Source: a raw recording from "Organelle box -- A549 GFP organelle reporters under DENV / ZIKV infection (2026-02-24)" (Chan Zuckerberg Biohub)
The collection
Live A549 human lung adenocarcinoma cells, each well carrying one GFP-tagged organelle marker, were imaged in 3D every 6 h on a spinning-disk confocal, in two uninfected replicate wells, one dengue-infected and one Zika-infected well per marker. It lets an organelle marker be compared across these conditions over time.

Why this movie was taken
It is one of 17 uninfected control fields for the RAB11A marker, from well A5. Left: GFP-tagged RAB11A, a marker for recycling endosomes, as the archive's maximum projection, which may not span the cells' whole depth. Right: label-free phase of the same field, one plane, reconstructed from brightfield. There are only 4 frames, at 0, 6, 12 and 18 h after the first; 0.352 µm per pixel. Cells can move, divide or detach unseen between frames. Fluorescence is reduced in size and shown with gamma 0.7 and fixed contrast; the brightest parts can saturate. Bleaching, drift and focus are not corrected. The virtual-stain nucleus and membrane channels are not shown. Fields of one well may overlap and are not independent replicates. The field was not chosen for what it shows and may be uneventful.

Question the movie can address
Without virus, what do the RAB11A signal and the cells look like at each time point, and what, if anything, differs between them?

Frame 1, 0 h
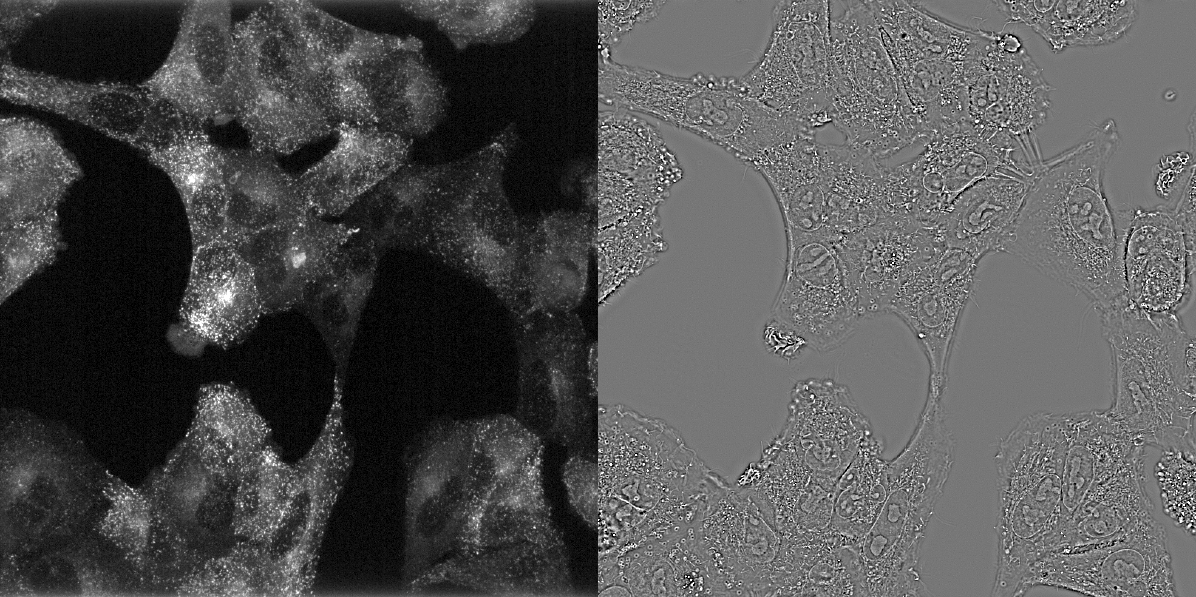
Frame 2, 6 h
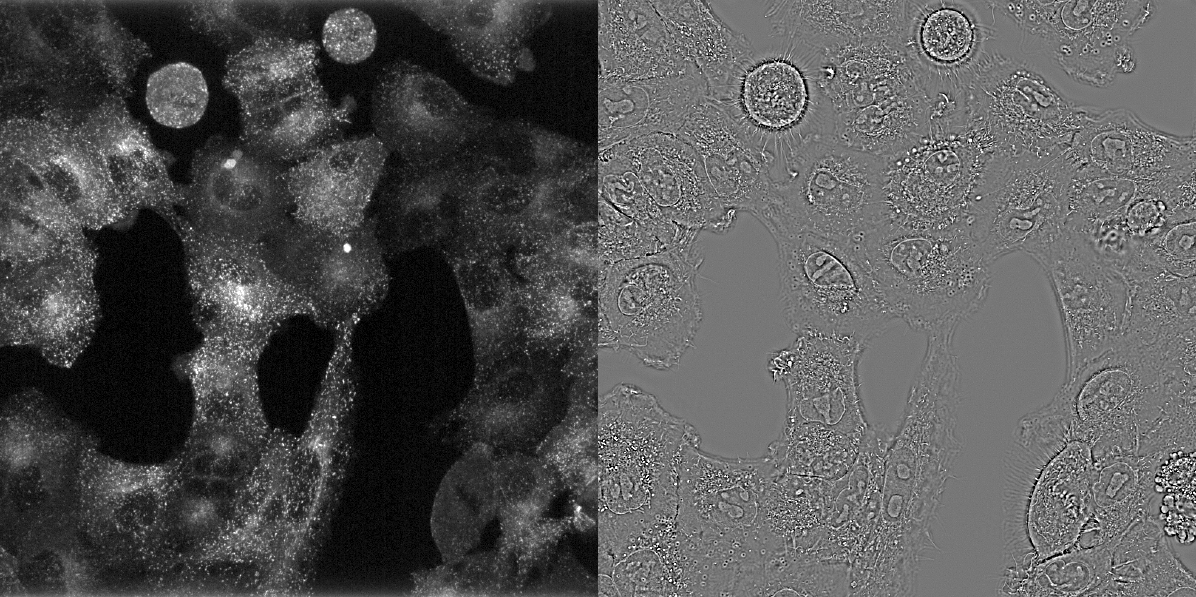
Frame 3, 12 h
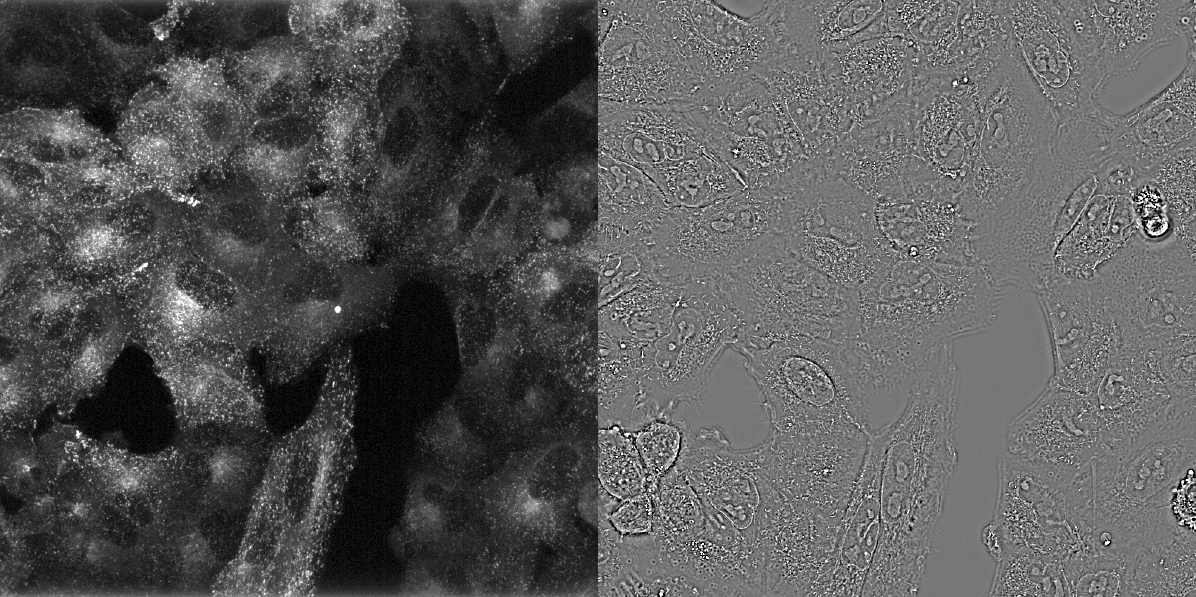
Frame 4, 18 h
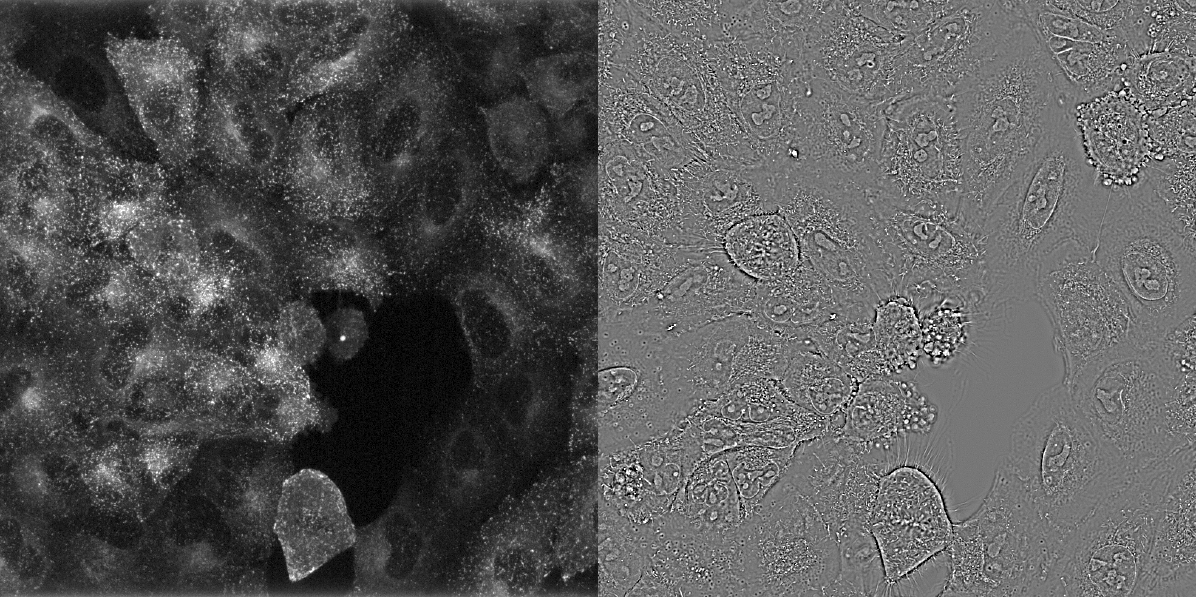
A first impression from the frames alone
A RAB11A patch may compact into a round body that shrinks over many hours and stays with one rounding cell. Seen: at 0 h a dim cell has a bright, irregular, lobed RAB11A patch. At 6 h a dim cell in about the same place has a smooth, round, very bright body. A similar but smaller body is there at 12 h, and at 18 h one lies inside a small sphere (earlier notes: about 2.8 to 1.7 µm from 6 to 18 h). Known: a normal recycling compartment usually loosens or disperses when a cell rounds. Inference: this may be one structure going from loose cluster to compact condensate, GFP aggregate or sequestered endosomes in an uninfected cell. That matters because such a body could be mistaken for a viral effect. The 0 to 6 h link is weaker than the later ones.

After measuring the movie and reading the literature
A bright dot fades in a dim cell
In one uninfected human lung cell field, a very bright, dense, round dot of GFP-RAB11A signal is seen at three of four time points and loses at least about half its light, but the movie cannot prove that it is one dot, that it truly shrinks, or that it formed from a looser patch.

What cannot be tested comes first: with one GFP channel and 6 h gaps, nothing here shows what the body is made of, what made it, or that it is the same body each time.

What is seen is one candidate body, in 3 of 4 frames of 1 of 6 movies. At 6, 12 and 18 h it is compact, round and clipped by the display, in a dim region beside the gap. At 6 and 12 h a dense phase spot coincides, a match reached by none and 0.12% of nearby points. At 18 h the host is a globule-filled sphere in which 9.4% of points do as well, so phase adds little.

The body loses light, at least about 2.2-fold from 6 to 18 h. Shrinkage is not secure. A fixed display level gives 3.10, 2.54 and 1.99 µm, but a clipped spot that only dims would also narrow at that level. The Gaussian width does not fall from 12 to 18 h, and the phase spot stays at 2.18, 2.06 and 2.06 µm. So the better word is fading.

The 0 h patch is lobed and unclipped, with a Gaussian width about three times the later body's, and lies in the juxtanuclear glow. A second smooth lobed body lies in another dim cell at 6 h. Compaction from the patch is possible, not shown (about 25%).

No like body inside a cell was found in 0 of 5 other movies, 20 frames. That zero is limited: planted copies were recovered only 45-78% of the time, and the test misses the second smooth body in the main movie. Rarity supports, but does not prove, one body through 6, 12 and 18 h (about 70%).

At 18 h the host looks more like a dying cell than a daughter, from one frame; its neighbour is twice as bright.

I favour a GFP-RAB11A-rich aggregate (about 40%) over an engulfed apoptotic fragment (about 30%), whose size fits published bodies. Clustered endosomes or an autofluorescent body are possible.

Could display or projection make it? Clipping and gamma can make part of the size trend, and maximum projection could overlay an object above the cell; depth or focus could add to the 18 h fall. The phase match makes a pure artefact unlikely at 6 and 12 h.

The nearest paper opened follows aggresomes live in dividing cells (PMC1750924). What is left is one fading GFP-RAB11A case without virus, useful as a caution against calling such a body viral. Unclipped z-stacks every few minutes would settle it.

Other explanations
1. Engulfed apoptotic body or cell fragment being digested (about 30%). For: apoptotic bodies are 1-5 µm and averaged 2.27 µm in zebrafish epithelium, where epithelial cells engulf them (PMC6400930); dense in phase; fading; free refractile GFP debris in the same well (uninfected1_3, 18 h). Against: brighter than that debris (core 0.55); GFP usually dims in acid compartments in less than 12 h (established knowledge).
2. Clustered recycling endosomes or condensate (about 15%). For: the marker, and the 0 h patch in the juxtanuclear glow. Against: the top-ranked intracellular clusters in other movies are mostly star-shaped or irregular; the host keeps a separate glow at 6 h.
3. Autofluorescent or lysosomal dense body (about 10%). For: dense in phase. Not testable in one channel.
4. Something else (about 5%).
Cutting across these: unrelated bodies for at least one of the 6-12-18 h links (about 30%); two daughters at 18 h, one holding the body (about 15%; against it, twofold brightness and different phase texture); size change that is only dimming under a clipped display, or depth and focus at 18 h (not excluded).

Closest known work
Nearest: PMC1750924 (opened, passages). Same: a single fluorescent inclusion (aggresome) followed live in a cultured cell, kept by one daughter at division. Differs: polyglutamine protein, no RAB11A, no fading in the passages read. Left as new: one GFP-RAB11A case in an uninfected A549 cell that loses light.
PMC10695400 (opened, passages). Same: GFP-Rab11a in A549. Differs: enlarged Rab11a inclusions arise on influenza infection.
PMC13288479 (opened, passages). Same: A549, juxtanuclear aggregates. Differs: induced by West Nile or Zika virus; no RAB11A in the passages read.
PMC12852427 (opened, passages). Same: Rab11-containing spheres up to 2 µm. Differs: peripheral, only between prometaphase and telophase.
PMC6400930 (opened, passages). Same: size and uptake by epithelial cells. Differs: zebrafish, no RAB11A.
PMC5896254 (opened, passages). Same: RAB11A membranes engulf an organelle. Differs: damaged mitochondria.
PMC3072527 (not opened; abstract only). Same: endosomal protein at aggresomes. Differs: APPL1, proteasome inhibitor.

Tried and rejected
Phase correlation gave no usable phase-channel drift. The first detector missed the 18 h body and picked edge puncta; replaced, then tested by planting copies of the body: 45-78% recovered across the six movies, so its zeros are limited. The first phase-coincidence run stopped on a shape error and was repeated. 'Brighter than any cytoplasm' was dropped: clipping prevents the comparison. Secure shrinkage was dropped: the phase spot stays at about 2.1 µm. Hot pixel: rejected at 6 and 12 h by the phase match.

